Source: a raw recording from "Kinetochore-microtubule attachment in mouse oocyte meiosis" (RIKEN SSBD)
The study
The authors ask how the stability of attachments between kinetochores (the chromosome sites that bind microtubules) and microtubules is regulated during meiosis I, examining Aurora B/C kinases and the phosphatase PP2A.

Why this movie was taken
It is one of a set of live recordings of oocytes expressing different PP2A regulatory subunits (B55, B56 or PR72), each fused to three mEGFPs, apparently to compare where they are. Here the subunit is B55, according to the folder and file names. No drug or other treatment is mentioned. Left panel: confocal fluorescence, a maximum projection of 17 planes 1.5 µm apart, so depth is lost; green is the B55 fusion, magenta is H2B-mCherry (chromosomes). Right panel: transmitted light, middle plane only. Field 30 µm, 0.068 µm per pixel; 56 frames about 15 min apart, 0 to 824.3 min. The stage at the first frame is not recorded. Six frames are missing and black. Jumps of the whole field are probably microscope re-centring. Images are smoothed, gamma 0.8, with fixed contrast per channel, so a weak channel can be mostly background; bleaching is uncorrected. The recording was not chosen for what it shows and may be uneventful.

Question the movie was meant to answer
Where is the B55 fusion relative to the chromosomes over time, and does this change?

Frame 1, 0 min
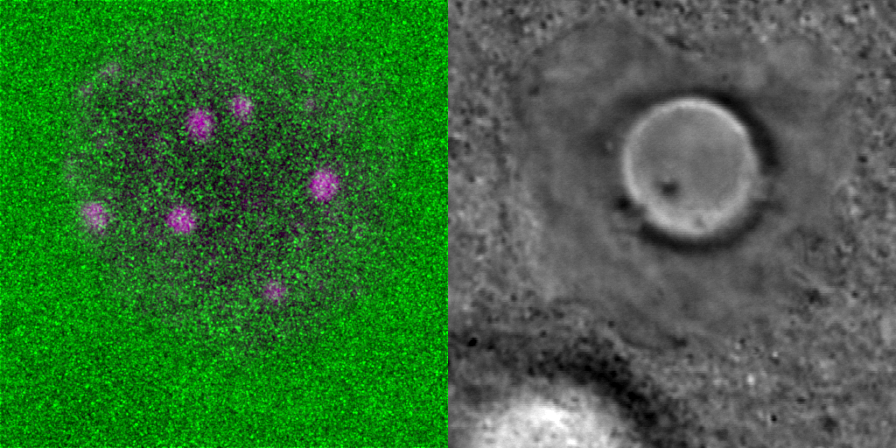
This is a fully grown or nearly grown mouse oocyte, still arrested in prophase of meiosis I. Its nucleus (the germinal vesicle) is intact: a smooth area about 20 µm across excludes the granular cytoplasm and holds one large, round nucleolus.

When such oocytes resume meiosis, Cdk1 activity rises, the envelope breaks down, and the paired homologous chromosomes (bivalents) condense. A spindle then assembles over several hours, and the homologues separate as a polar body is extruded. Meanwhile Aurora B/C phosphorylates kinetochore proteins and destabilises microtubule attachments, and PP2A opposes it. The regulatory subunit decides where PP2A acts: in other work B56 is recruited to kinetochores, whereas B55 mainly reverses Cdk1 phosphorylation. The movie asks whether B55 ever gathers on chromosomes.

For now B55 is largely cytoplasmic, its signal clearly lower over the nucleus. The envelope therefore still keeps the two compartments apart. Some of the remaining nuclear signal probably comes from cytoplasm above and below in the projection, so a small nuclear pool cannot be excluded. H2B-mCherry marks about six separate clumps, probably heterochromatin where centromeres cluster, some near the nucleolus. They are not condensed bivalents, and B55 shows no convincing enrichment on them.

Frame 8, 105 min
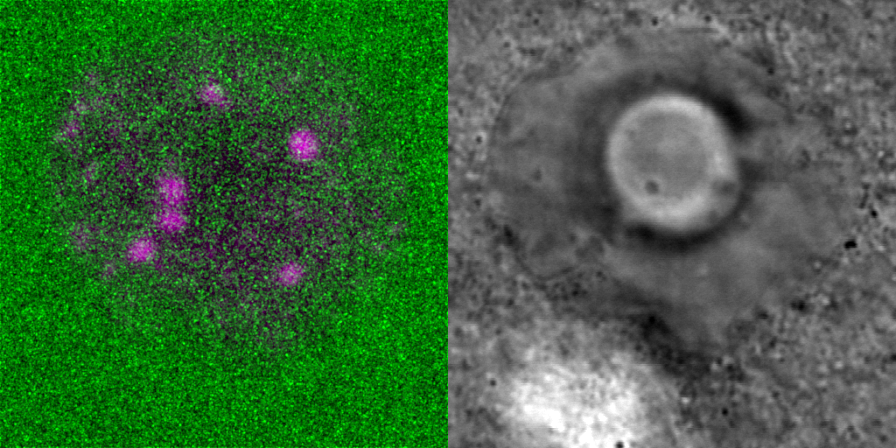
The oocyte has not resumed meiosis. Its envelope still holds B55 mostly outside the nucleus, the nucleolus persists, and H2B-mCherry still marks about six compact clumps rather than condensing bivalents. B55 shows no enrichment on them. The modest dimming of cytoplasmic B55 could simply be bleaching, so it is not evidence of loss or entry into the nucleus.

The nucleus is mechanically active, however. Its border changes shape from frame to frame, with a curved fold at the edge near 75 min and a lopsided, angular outline by 105 min. In other mouse oocyte studies, cytoplasmic actin and microtubules agitate the envelope and stir the nuclear interior, which is a likely cause here. Envelope ruffling can also precede breakdown, but the barrier is holding.

The clumps change their arrangement too, and two draw together from 75 to 105 min. Nuclear rotation combined with the projection could produce this, so contact or fusion is not established.

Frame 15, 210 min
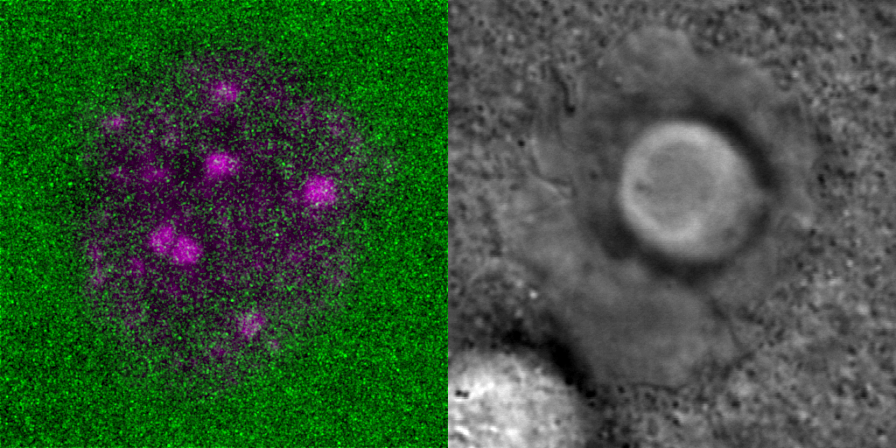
The oocyte is still arrested at 210 min, with its nuclear barrier working: cytoplasmic B55 stays largely excluded, the nucleolus is intact and H2B-mCherry marks discrete clumps without bivalent condensation. Fully competent mouse oocytes released from inhibition usually break down their nucleus within about two hours. This one may therefore be held arrested by high cAMP or not yet fully competent; H2B shows no continuous ring around the nucleolus, which fits a less mature chromatin state, but the movie cannot decide.

The envelope keeps deforming, with scalloped edges at 180 min and a notch and lobed outline by 210 min, so its earlier ruffling was not imminent breakdown. The chromatin clumps also rearrange: the pair close at 105 min is probably apart by 180 min, and one then lies beside another neighbour. That argues against fusion.

Cytoplasmic B55 has dimmed further, perhaps through bleaching, while diffuse nuclear H2B is more evident. B55 still shows no enrichment on chromatin.

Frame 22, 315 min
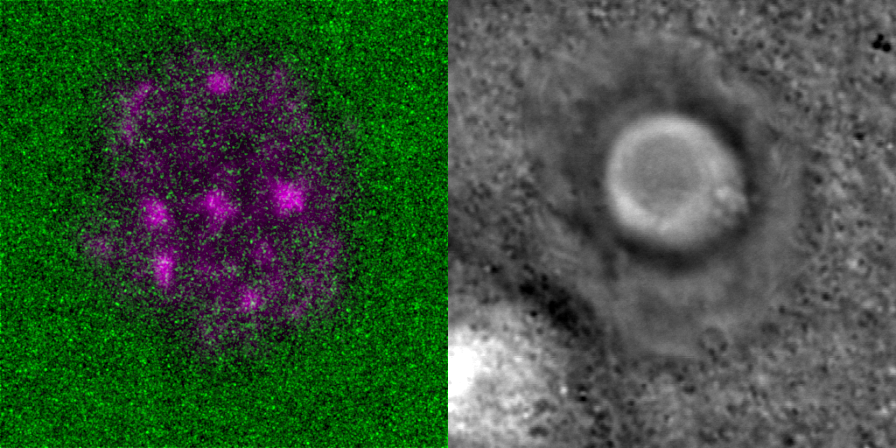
The oocyte remains in prophase arrest through 315 min. B55 is still mainly cytoplasmic, the nucleolus persists, and H2B-mCherry marks separate clumps rather than bivalents.

The chromatin continues to be moved around slowly inside the nucleus. Two clumps lying side by side at 210 and 225 min are clearly apart by 240 min. One of them then draws near another neighbour around 270 to 285 min, and they separate again by 315 min. This strengthens the case for passing encounters rather than fusion, though the projection could hide differences in depth.

The envelope keeps flexing, with scallops at 285 min giving way to broad lobes at 300 min, as expected if the cytoskeleton pushes on a flexible nucleus. It also lies close to a large bright body in the cytoplasm, perhaps an injection oil droplet.

At 315 min the chromatin-containing area looks narrower and its diffuse H2B more evident. One frame cannot separate shrinkage from reorientation, and B55 exclusion argues against breakdown. B55 still shows no chromatin enrichment.

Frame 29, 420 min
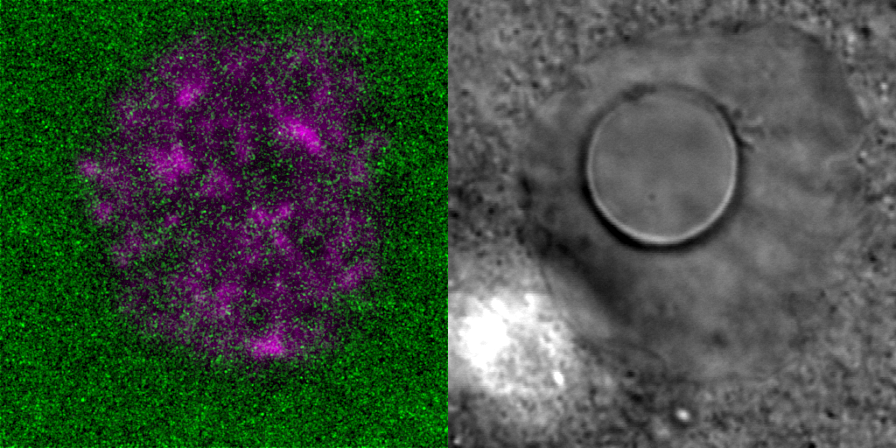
The oocyte stays in prophase arrest through 420 min: the nucleolus is intact, B55 remains mainly outside the nucleus, and H2B-mCherry shows no condensed bivalents. The chromatin area stays small after 315 min, still only about 21 by 20 µm at 345 min, and recovers its earlier breadth gradually, by 420 min. The B55-poor area does not shrink with it, so the nucleus itself probably kept its size while its chromatin was turned or redistributed.

The envelope is locally folding beside the bright cytoplasmic body. It appears pleated at 345 min, makes small loops at 390 min and shows thin curved lines at 420 min. These changing folds suggest slack membrane being pushed by the cytoskeleton, perhaps against that body.

The chromatin loses its sharply clumped look little by little across the interval, with fainter patches from 390 min and an elongated clump at 420 min. The nucleolus rim sharpens at 390 min, showing a focus shift, but the clumps were already losing contrast before that. Bleaching does not explain it, because diffuse nuclear H2B brightens. Early reorganisation or new H2B-mCherry entering the rest of the chromatin fits better. Cytoplasmic B55 is dimmer, and none gathers on chromatin.

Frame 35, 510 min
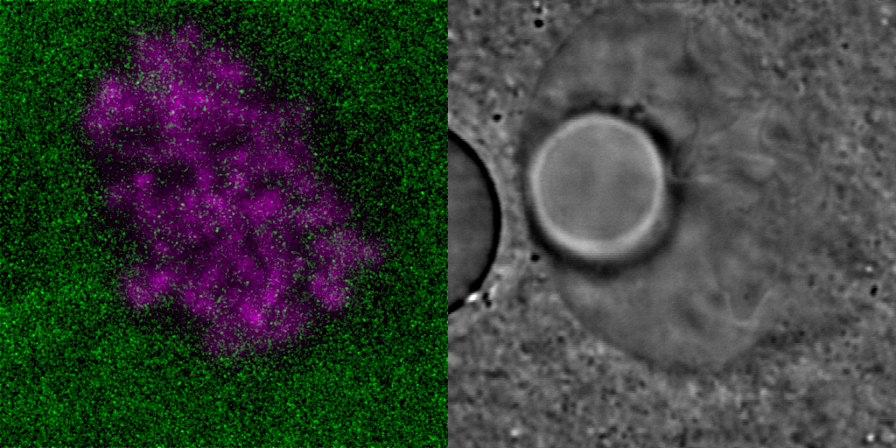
The oocyte remains in prophase arrest, with its nucleolus intact and B55 still mostly outside the nucleus, but its chromatin is being redistributed. The bright H2B clumps have blurred into a diffuse, cleft network. Its outline becomes indented on the side away from the nucleolus by 450 to 480 min and is a narrow, slanted mass by 510 min, no longer filling the nucleus, with a dark margin between it and cytoplasmic B55. No bivalents are visible, so this is not meiotic condensation. Partial withdrawal of chromatin from the envelope, nuclear deformation or a shift of the sampled planes could each contribute; the nucleolus does go in and out of focus.

The envelope is smooth beside the nucleolus, while thin folds and wavy lines lie on the opposite side. The bright cytoplasmic body, now a sharp-edged sphere, fits an oil droplet and is separated from the nucleus by cytoplasm, so my suggestion that folding depends on pressing against it is weakened. Slack membrane moved by the cytoskeleton remains plausible. Cytoplasmic B55 is dimmer still, and none collects on chromatin.

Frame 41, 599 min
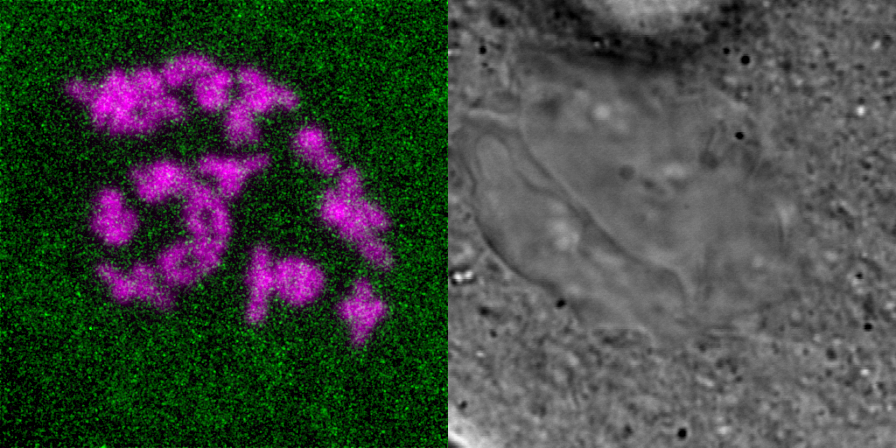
The oocyte has resumed meiosis: its nuclear barrier fails between 570 and 585 min. At 570 min the chromatin-free nuclear space still excludes B55 and the nucleolus is intact. By 585 min B55 fills the gaps between chromosomes at about its cytoplasmic level, and the nucleolus is gone, as expected when rising Cdk1 activity dismantles both. Organelles mix in more slowly, since a smooth area still excludes granules at 599 min, crossed by long lines that are probably collapsed envelope.

The envelope folds deeply from 540 min while chromatin gathers into coarser masses. These then resolve into separate, brighter H2B bodies by 599 min, some ring-shaped or cross-like, as condensing bivalents would be; several still overlap or touch. My statement that the 510 min change was not meiotic condensation was too firm, as it may have been its beginning, and the oocyte was evidently competent.

B55 now has access to the chromosomes but shows no clear enrichment on them.

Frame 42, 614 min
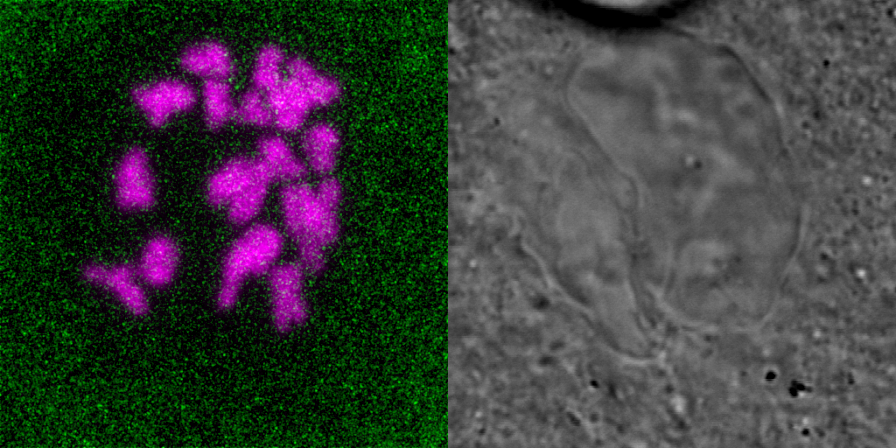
The oocyte's chromosomes continue to compact after the barrier failure. H2B-mCherry marks shorter, denser and more distinct bodies, and the open ring-like outlines of 599 min are no longer evident. About a dozen bodies or groups can be made out, fewer than the 20 bivalents of a mouse oocyte, so several probably overlap. Their greatest span in projection has narrowed from roughly 27 to 21 µm, which could be early gathering by microtubules or collapsing envelope, or simply a turn of the whole group; the spindle is not labelled.

The former nucleus keeps its identity as two smooth, thinly outlined lobes that still lack granules, so membrane remnants probably persist and slow organelle mixing.

B55 changes again. Having reached its cytoplasmic level between the chromosomes at 585 and 599 min, it is now at only about half the displayed level of cytoplasm 8 to 11 µm away. The distant cytoplasm has not dimmed, so bleaching cannot account for this. The dim area roughly matches the smooth lobes, so B55 may be leaving or being shut out of this organelle-poor region, though a shift in sampled depth could contribute. B55 shows no convincing enrichment on chromosomes.

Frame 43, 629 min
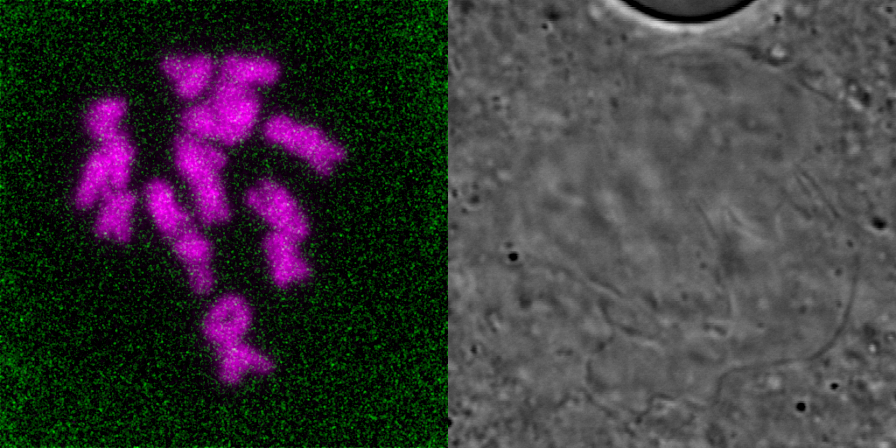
The oocyte's chromosomes are now well-defined condensed bodies that have rearranged so much in 15 min that individuals cannot be matched. H2B-mCherry marks rods about 5 µm long, some lined up or touching, and one small ring beside a forked body, shapes expected of homologues held together by crossovers. The group spans about 23 µm along its long axis, little changed from 614 min, so the earlier narrowing has neither progressed nor clearly reversed. Microtubules and actin probably move the chromosomes, but neither is labelled, and no compact ball or metaphase plate has formed.

The two smooth lobes have lost most of their outline. Short lines and one long curved strand remain, consistent with envelope breaking into remnants, while the granule-poor area persists, so organelles are still slow to enter.

B55 remains sparse between chromosomes, clearly below its level in cytoplasm farther away, and shows no enrichment on them.

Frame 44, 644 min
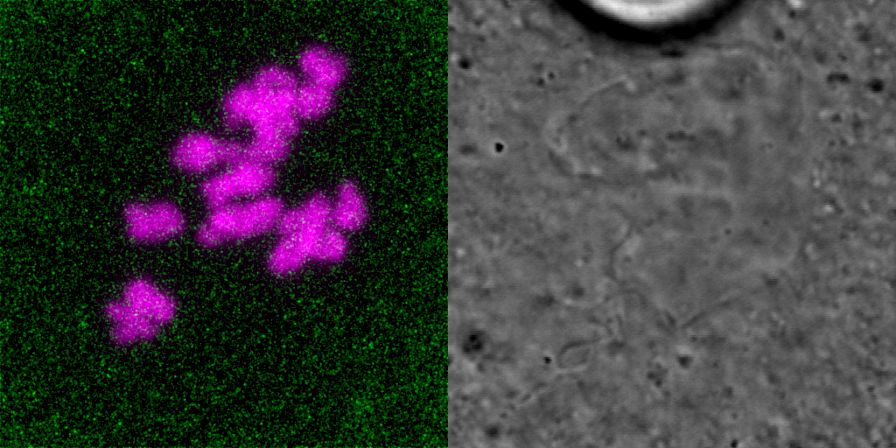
The oocyte's chromosomes are still being shuffled rather than aligned. H2B-mCherry marks a more crowded main group, with two neighbouring rods lying nearly parallel and clustered or overlapping bodies on either side, while a squat body and a lobed one sit apart from it. The whole set spans about 25 µm, slightly more than at 629 min, so partial clustering has not become overall gathering. In other mouse oocytes, microtubules first form a ball-shaped spindle without poles, which later elongates (PMC12214816), so an early spindle here could hold bivalents without yet lining them up. Rotation in the projection could also crowd them.

The old nuclear territory is losing its identity. Its boundary is now broken into faint curves, strands and a small closed loop, probably envelope remnants, and a few dark granules lie within the formerly smooth area, suggesting that organelles are beginning to enter, although a different plane could contribute.

B55 remains faint around the chromosomes, below its level farther out, and shows no enrichment on them.

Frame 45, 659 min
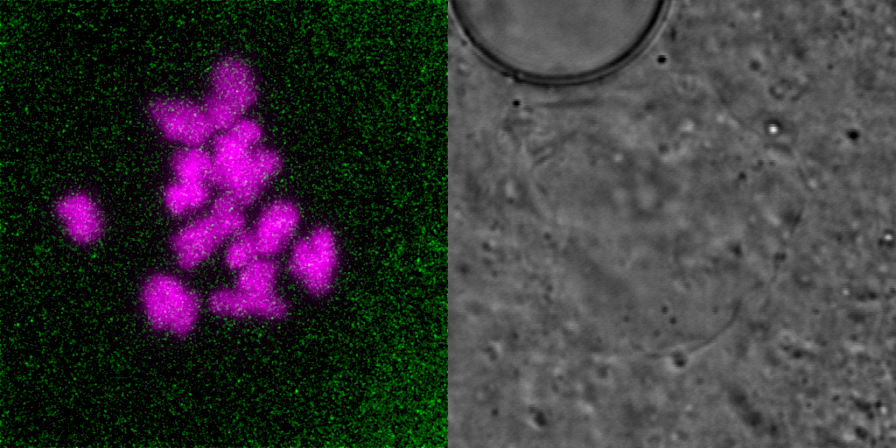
The oocyte's chromosomes form a rounder group, though not yet a ball or plate. The set spans about 19 µm along its longest axis, against about 25 µm at 644 min, but the area it encloses is unchanged at about 220 µm². It has changed shape or orientation more than it has packed together. Most bodies form one elongated group, while a compact oval one stays several micrometres away. Rotation in projection is the simplest reading; microtubule-driven gathering is plausible but unproven. Many H2B-mCherry bodies look short and stubby, consistent with further compaction or with bivalents seen end-on.

I was too quick to say the old nuclear territory was losing its identity. In this plane a long, thin arc still bounds a rounded, granule-poor area on one side, with folded strands near the oil droplet. Most chromosomes project within it and the isolated one lies at its edge, so envelope remnants may still hold organelles back, although small granules occur inside.

B55 remains sparse around the chromosomes and brighter in cytoplasm farther away, with no enrichment on them.

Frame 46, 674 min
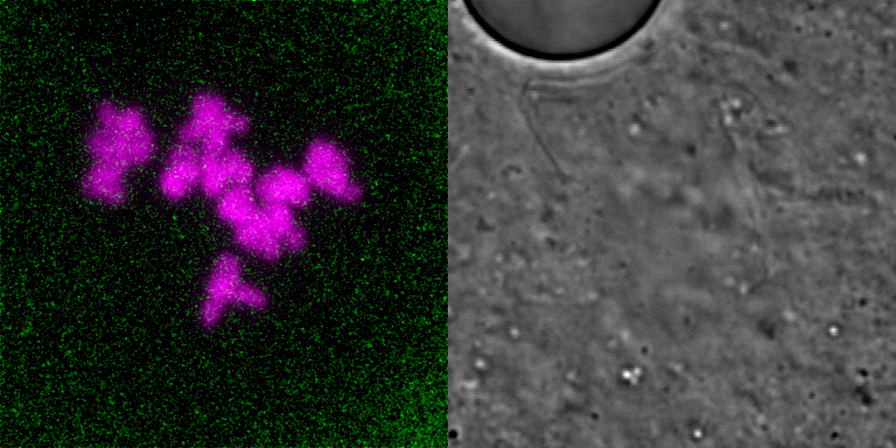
The oocyte's chromosomes have rearranged beyond individual tracking and crowd into the smallest outline since the barrier failed, about 190 µm² against 223 µm² at 659 min, while the greatest span stays near 19 µm. Most H2B-mCherry bodies now touch or overlap in a branching chain, with a lobed cluster to one side and a three-armed body on its own. Its arms may belong to one bivalent seen in a favourable orientation or to two overlapping ones. About 90 min after the barrier failed there is no ball or plate. Modest microtubule-driven gathering would fit, but so would more overlap in projection.

The long arc bounding the old nucleus is no longer visible. Thin strands, probably envelope remnants, persist beside the oil droplet and on the opposite side, with most chromosomes between them, while granules lie in part of the formerly smooth area. This favours continuing breakdown and organelle entry, although the focus has shifted.

B55 stays sparse around the chromosomes, brighter in distant cytoplasm, and not convincingly enriched on them.

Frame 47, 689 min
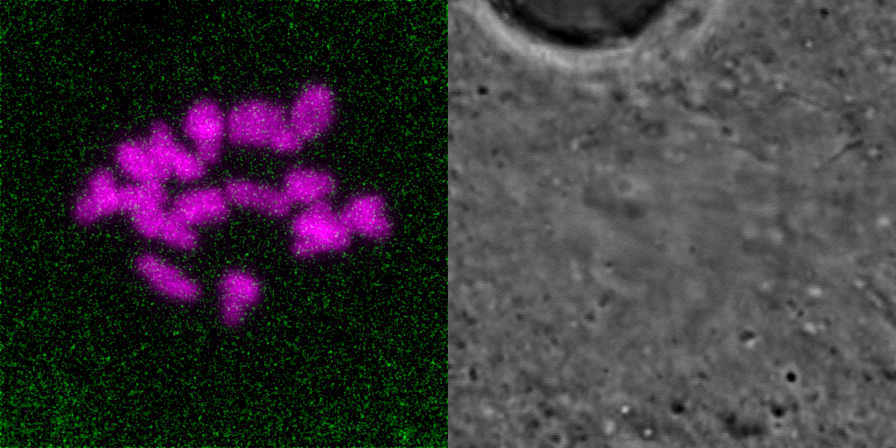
The oocyte has opened out its chromosome group rather than gathering it. The branching chain of 674 min is replaced by several loose rows with gaps between them, and the set spans about 21 µm, up from about 19 µm. Roughly 16 to 18 H2B-mCherry bodies can be made out, close to the 20 expected bivalents, so less overlap in projection probably accounts for much of the change. Many are stubby rods or ovals, consistent with compact bivalents. Nearly two hours after the barrier failed there is no ball or plate, but other oocytes in this set are equally open at this point, with spans of about 22 to 24 µm, so this is ordinary early prometaphase rather than a sign of a weak spindle. Rotation could also spread the group.

A broad granule-poor zone still surrounds the chromosomes, with organelles mostly at its edges, which weakens my case at 674 min for organelle entry. The long strands beside the droplet are gone from view, but a short one remains on the opposite side and the droplet's blurred rim shows a focus shift, so membrane loss is unproven.

B55 remains sparse here, slightly brighter in distant cytoplasm, without chromosome enrichment.

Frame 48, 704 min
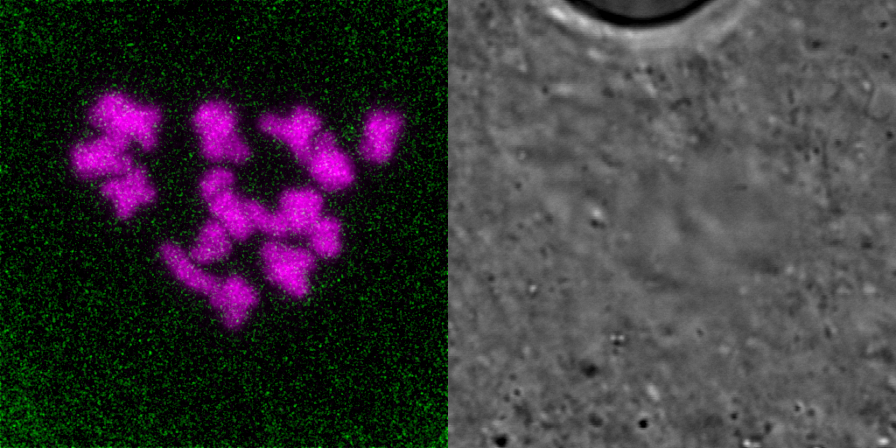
The oocyte still has not gathered its chromosomes about two hours after its nuclear barrier failed. The set spans about 22 µm, little changed from 689 min, but its members have regrouped: three or four H2B-mCherry bodies now form a cluster separated from the rest by a clear gap, one oval body lies alone at the opposite end, and the others form a branched central group. For once, a pair can tentatively be followed: the slender rod and the squat body beside it keep their shapes and general positions while the gap between them closes. Neighbours shifting differently suggests local movement, probably by microtubules or actin, as well as any rotation of the group, though depth is lost.

Granules now lie among the outlying chromosomes, leaving a smaller smooth patch, about 10 µm across and faintly streaked, near the central group. This could be shrinking nuclear territory or an early spindle region excluding organelles, but focus also shifts.

B55 remains sparse around the chromosomes, with no enrichment on them.

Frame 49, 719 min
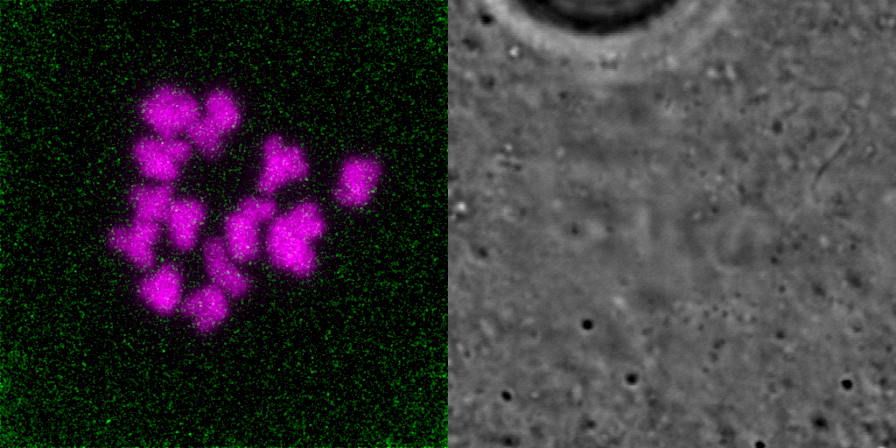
The oocyte draws its outlying chromosomes nearer the rest, but still has no compact ball or plate well over two hours after its nuclear barrier failed. The set narrows from about 22 to 18 µm, and the gap that isolated a cluster at 704 min is gone. The H2B-mCherry bodies now form a loose, open arrangement, with a long row on one side. An oval body, probably the same loner as before, stays apart but closer to its neighbours. Microtubule-driven gathering could do this, yet earlier narrowings reversed, so rotation remains possible. The rod and squat body I followed can no longer be matched confidently.

A thin, bent strand just beyond the loner, probably an envelope remnant, shows that some membrane persists. The smooth, streaked patch of 704 min has lost its definition, which weakens my early-spindle suggestion, although focus has shifted.

B55 remains sparse around the chromosomes, with no enrichment on them.

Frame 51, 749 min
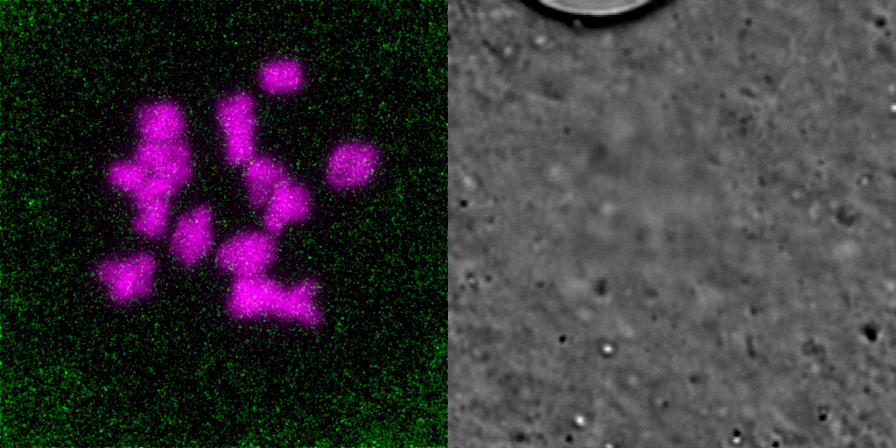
The oocyte has again loosened its chromosome group, more than two and a half hours after its nuclear barrier failed. The set spans about 20 µm, up from 18 µm at 719 min, so that narrowing was not sustained gathering. A second H2B-mCherry body now stands apart as well as the oval one, while others crowd into a tight column on one side and a loose chain through the middle. Local movement by microtubules or actin could do this, but so could rotation, and the 30 min gap prevents tracking.

One chromosome body is about 5 µm long with a slight waist: a bivalent stretched between its homologues, or two lying end to end. The bodies share no orientation, so nothing here shows bivalents aligned on a bipolar spindle.

The envelope strand is out of view, but the droplet's sharper edge shows a focus shift, so its loss is unproven. The zone around the chromosomes is still granule-poor. B55 remains sparse there, brighter in distant cytoplasm, without chromosome enrichment.

